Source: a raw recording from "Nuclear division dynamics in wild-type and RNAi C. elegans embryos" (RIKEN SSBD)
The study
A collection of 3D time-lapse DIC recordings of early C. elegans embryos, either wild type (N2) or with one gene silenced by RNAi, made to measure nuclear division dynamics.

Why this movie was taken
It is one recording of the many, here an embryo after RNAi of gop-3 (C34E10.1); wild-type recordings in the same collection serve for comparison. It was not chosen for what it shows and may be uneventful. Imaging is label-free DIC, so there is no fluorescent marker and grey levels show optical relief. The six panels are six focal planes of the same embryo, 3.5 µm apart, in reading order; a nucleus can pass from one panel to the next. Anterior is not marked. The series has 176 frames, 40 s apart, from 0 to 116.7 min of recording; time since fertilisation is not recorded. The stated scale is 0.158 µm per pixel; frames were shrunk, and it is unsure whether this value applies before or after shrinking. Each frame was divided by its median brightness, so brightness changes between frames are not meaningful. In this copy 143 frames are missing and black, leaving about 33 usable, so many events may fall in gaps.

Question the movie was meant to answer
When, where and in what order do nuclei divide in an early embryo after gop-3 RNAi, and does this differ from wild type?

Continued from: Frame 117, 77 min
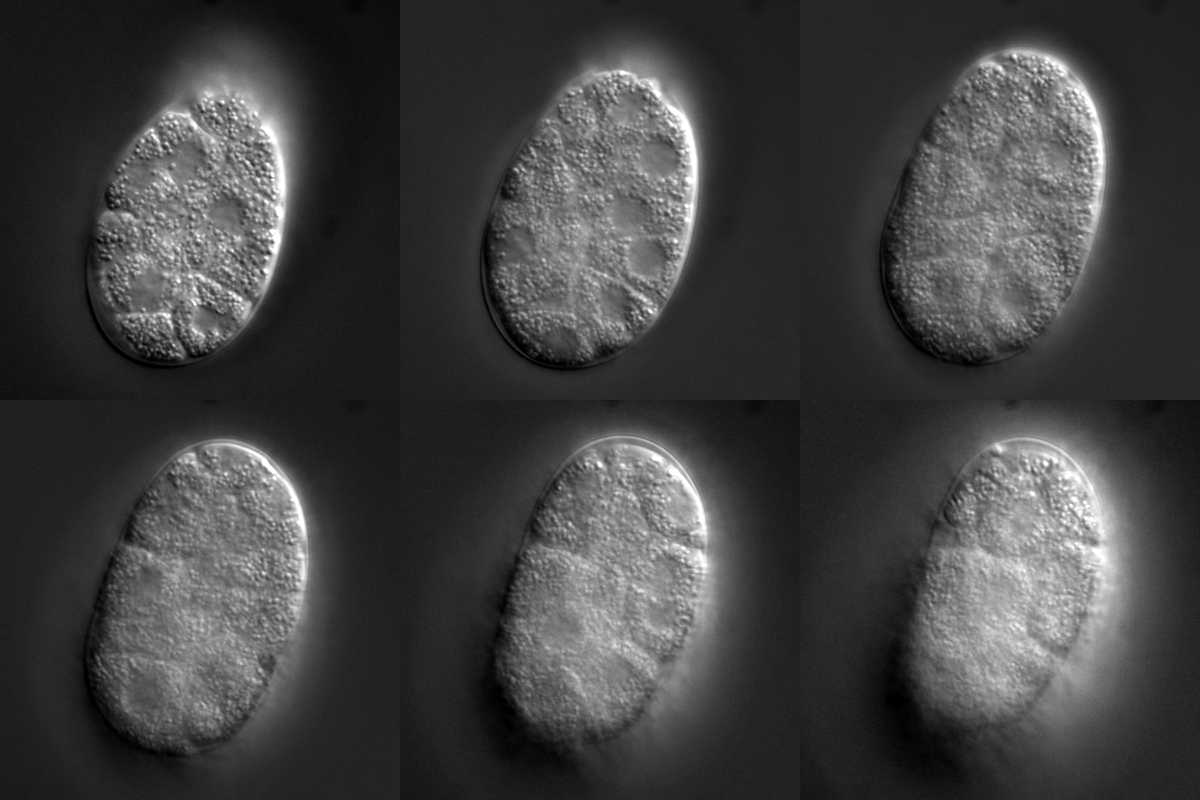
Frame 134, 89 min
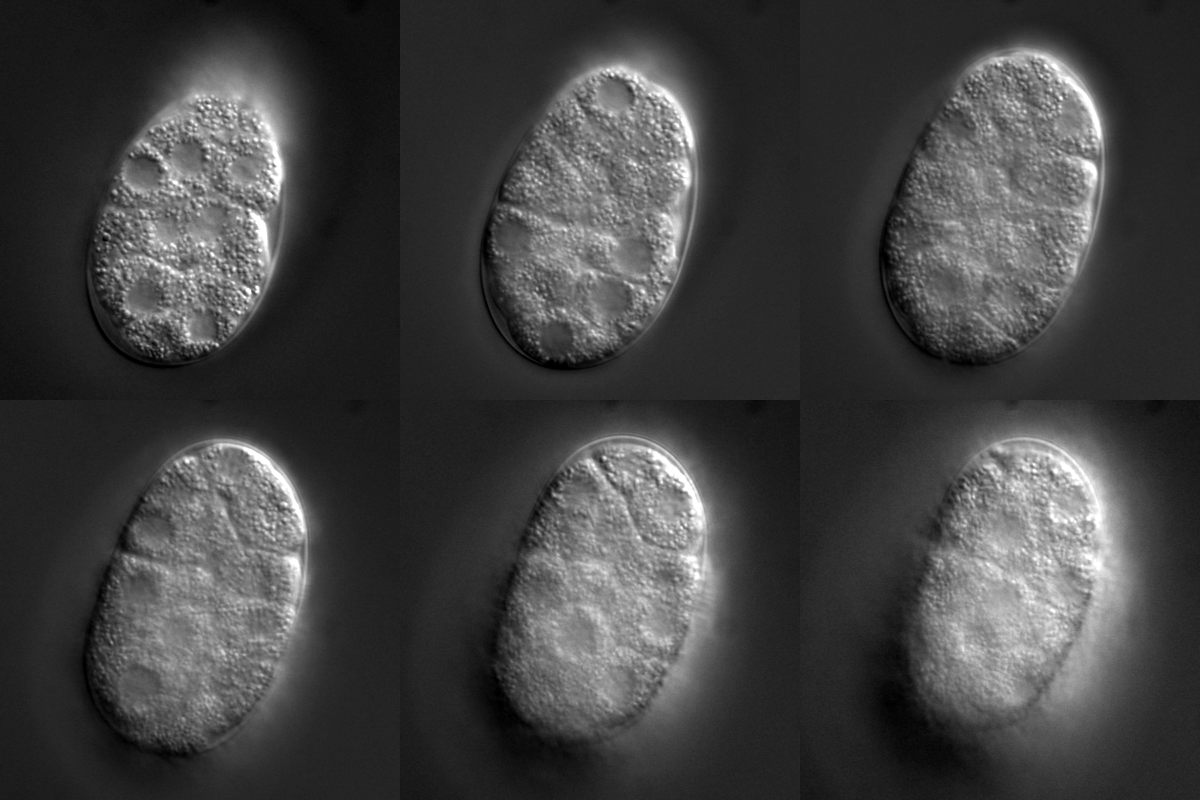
The AB lineage is back in interphase, and MSa and MSp have followed it into mitosis, so the mid-20s cell count is probably near. Crisp round nuclei in the shallow and far-anterior AB cells, with others deeper, confirm the round inferred at 77 min, though all 16 cannot be counted.

The MS daughters still had large ventral nuclei at 81 min. By 89 min these are gone, and pale, ill-defined patches lie in the shallow cells near a notched ventral flank. This fits MS division, but reshuffling could contribute.

The presumptive Ea and Ep nuclei remain intact, and Ea's now lies farther from the ventral shell, where a gap has opened. In wild type, gastrulation begins at about 26 cells, when myosin gathers in the apical cortex of the two E cells and they ingress by apical constriction [PMC10081768]. This may be its start, though inward nuclear movement alone is insufficient evidence.

The two small posterior nuclei beside Ep's persist as separate cells, supporting P3's division into D and P4. C-lineage staging is unresolved. The AB-before-MS order survives *gop-3* RNAi.

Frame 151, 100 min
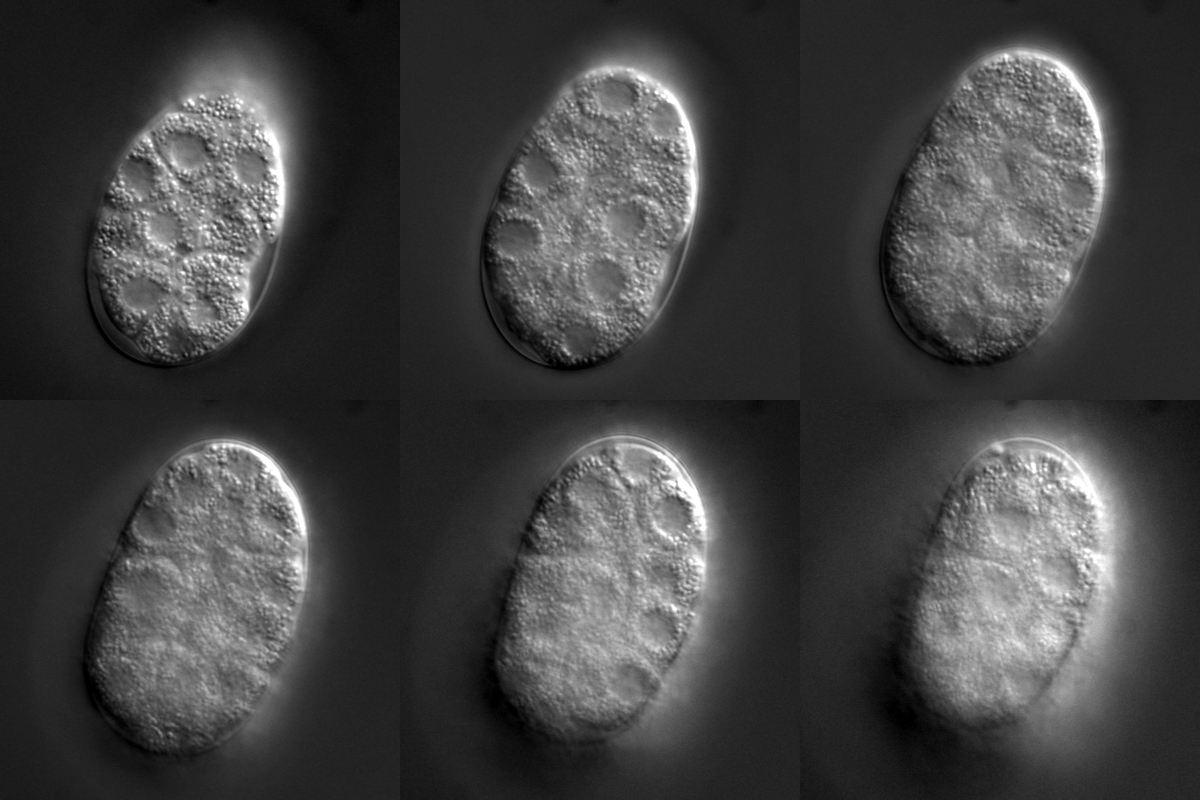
The embryo is between major AB rounds: anterior and dorsal AB cells still have rounded nuclei, in the same arrangement as at 89 min and some larger and clearer, as continued import would produce. These nuclei are still intact about 26 min after the last AB envelope breakdown. In two wild-type recordings of this collection the same cells re-enter mitosis after roughly 20-23 min, so the embryo remains slower than they were. A distinct nucleus now occupies the shallow ventral region where pale patches lay, so at least one presumptive MS descendant has probably returned to interphase, although all four cannot be traced.

The Ea and Ep nuclei remain intact about 34 min after birth. This delay matches the gap phase the E lineage normally acquires around gastrulation. Ea's nucleus has moved anteriorly and slightly inward, while the embryo surface beside the E cells remains away from the shell. This is compatible with ingression, but no apical closure by neighbours is resolved.

The large deep posterior nuclei, probably C daughters', have disappeared, suggesting mitosis or division, though movement out of focus is possible. New deep ventral nuclei and the loss of the oblique anterior border show extensive repacking. No nuclear arrest is apparent after *gop-3* RNAi.

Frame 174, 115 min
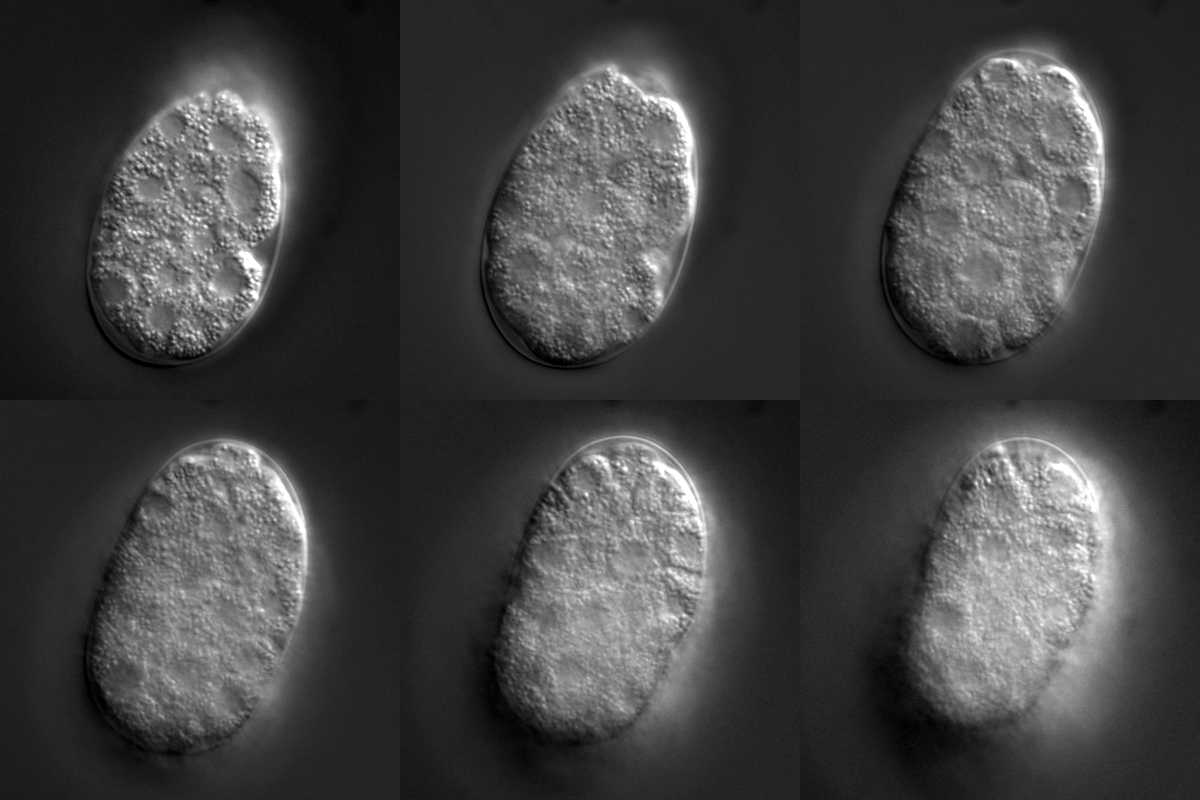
The AB lineage has probably gone through another round, from about 16 toward 32 cells, with mitosis itself falling in the gap. Smaller, more closely packed nuclei now fill the shallow plane, and new clefts divide the anterior end into small lobes. Most of the large deep nuclei have gone, so some cells may still be in mitosis, though depth limits the count.

The case for gastrulation is stronger. The presumptive Ea and Ep nuclei no longer appear in the second plane, and two large cells lie near the same central positions one plane deeper. The anterior one has rounded up behind a sharp border and its centre is granular, with only a small ragged clearing; the posterior one keeps a wider clearing without a crisp rim. Both are therefore probably at the onset of mitosis, about 50 min after birth, as wild-type E daughters round up and lose their nuclei once inside. The embryo's outline has barely shifted, which argues against focus drift, but identity cannot be traced across 15 minutes. On the ventral flank, the broad gap under the shell has narrowed to a sharp cleft between two bulging cells with clear nuclei. Neighbours may be closing over ingressing E cells, as in wild type, although recent cleavage could also form this cleft. *gop-3* RNAi still shows no arrest.

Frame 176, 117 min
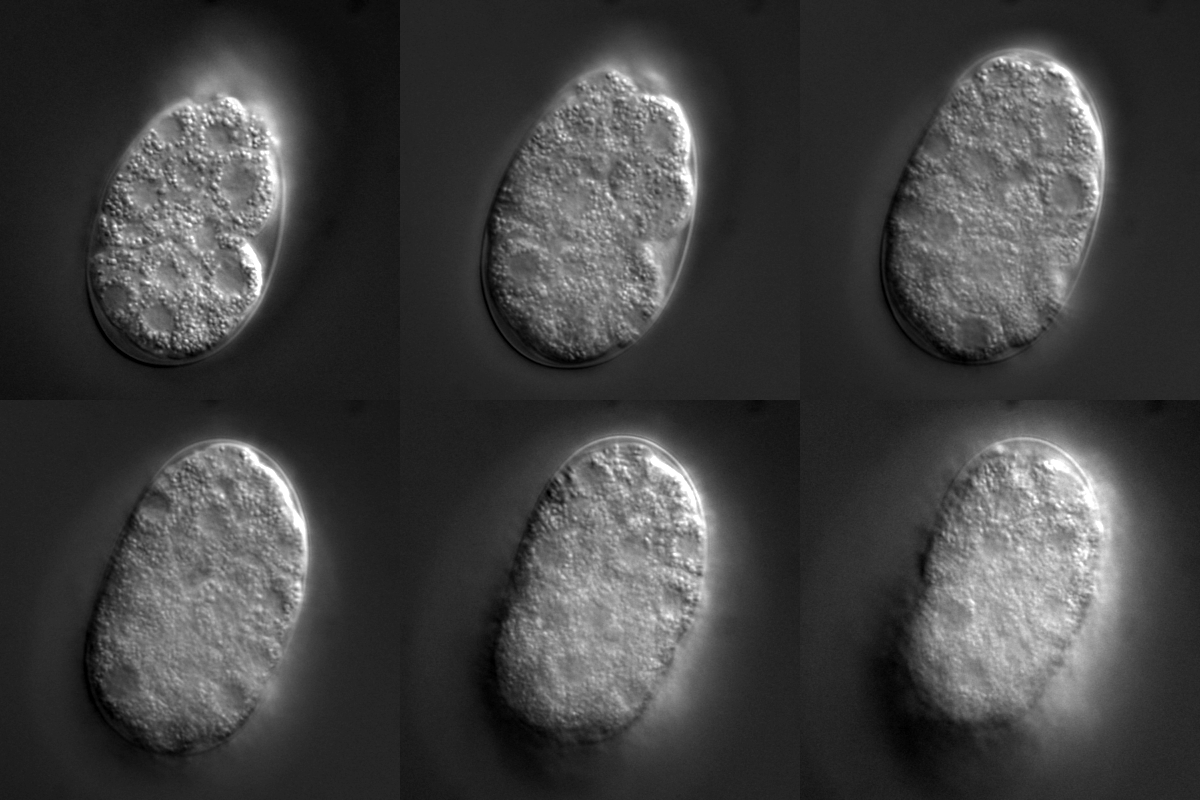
The presumptive Ea and Ep are probably in their delayed division. At 115 min they were already rounded or losing their nuclear rims; by 117 min the remaining clearings and sharp borders have dissolved into even granular cytoplasm in the third plane. Nuclei near the ventral flank and posterior end stay in that plane, which argues against drift of the whole embryo, though further inward movement could also hide the E cells. Division about 50 min after birth fits the gap phase of the E lineage, though in one wild-type recording of this collection the E daughters reached it after only about 40 min. No spindle or furrow is resolved.

The shallow AB-region nuclei are rounder and clearer, consistent with post-mitotic import. Two deeper central nuclei have faded, through mitosis or movement.

The ventral cleft has opened into a rounder gap rather than sealed, weakening the 115 min suggestion of closure over the E cells. The recording ends with a wild-type-like order and no nuclear arrest after *gop-3* RNAi, but with cell cycles longer than those of wild-type embryos in the same collection. One embryo cannot tell whether the RNAi or the recording temperature slowed them.

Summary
The embryo divided by rapid cleavage, in which lineage-specific clocks, spindle orientation and cortical mechanics turn one cell into unequal, differently timed lineages. Pronuclei met near mid-embryo by 0 min, and a lengthwise spindle stood by 5 min. By 17 min an unequal cleavage had left a larger AB and a smaller P1, consistent with PAR polarity. AB divided at about 22-23 min and P1 by 25 min, and all four nuclei had re-formed by 31 min. ABa and ABp entered mitosis together at about 36 min; EMS followed by 43 min and P2 probably by 48 min. AB cells then probably entered mitosis near 53 and 72-75 min, with another round lost between 100 and 115 min. MS and E divided at 63-66 min, C probably by 72 min and P3 probably by 77 min. MS daughters probably divided around 89 min. Presumptive E daughters moved inward and were probably entering mitosis at 115-117 min. Cells repacked inside the shell after each round as mitotic rounding and adhesion changed their contacts.

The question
The movie answers this partly. Order matches wild type: AB before P1 (22-25 min), then the AB pair, EMS and P2 (36-48 min), then AB cells ahead of MS/E, C and P3 (53-77 min). Anterior is the end opposite P1, so ABa's descendants lie there. Timing differs modestly. From AB's division, successive AB mitotic entries came after about 13, 17-18 and 20 min, against about 11-12, 13-15 and 16-17 min in wild-type recordings of this collection; the whole stretch took about 51 min, against 41-44. The slowing is about 20% and spread over every round, so order and ratios are preserved. Cause is open: early cycles change about 2.8-fold per 10 °C at 20 °C [PMC12394406], so a sample roughly 2 °C cooler would give the same result, and temperature is not recorded. Gaps of up to 12-15 min, limited depth and one embryo add uncertainty of a minute or two per interval.

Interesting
1. Cleavage ran about 20% slower without arrest or change of order, although *gop-3* encodes a SAM50 relative. Reduced mitochondrial energy supply could slow every cycle alike, but so could temperature. I am fairly sure of the slowing, not of its cause. Recording RNAi and wild-type embryos together at controlled temperature, with GOP-3 depletion and mitochondrial membrane potential measured, would separate these.

2. ABa's spindle ran through the depth and tilted as it lengthened (37-38 min), leaving its daughters at different anterior positions. This may be the chiral skew that sets left and right, which cortical torques drive in wild type [PMC4269833]. I am moderately sure of the tilt, but not of handedness, because plane order is unstated. Calibrated stacks with labelled spindles and cortical myosin, plus disruption of chiral flow, would test it.

3. Presumptive E cells waited about 50 min before dividing and lay deeper by 115 min, while the nearby ventral surface stood away from the shell. This suggests gastrulation with the usual long E cycle, stretched like the rest. Confidence is moderate, since identities were lost across gaps and the ventral gap did not seal. Histone and membrane markers with an endoderm reporter would settle it.

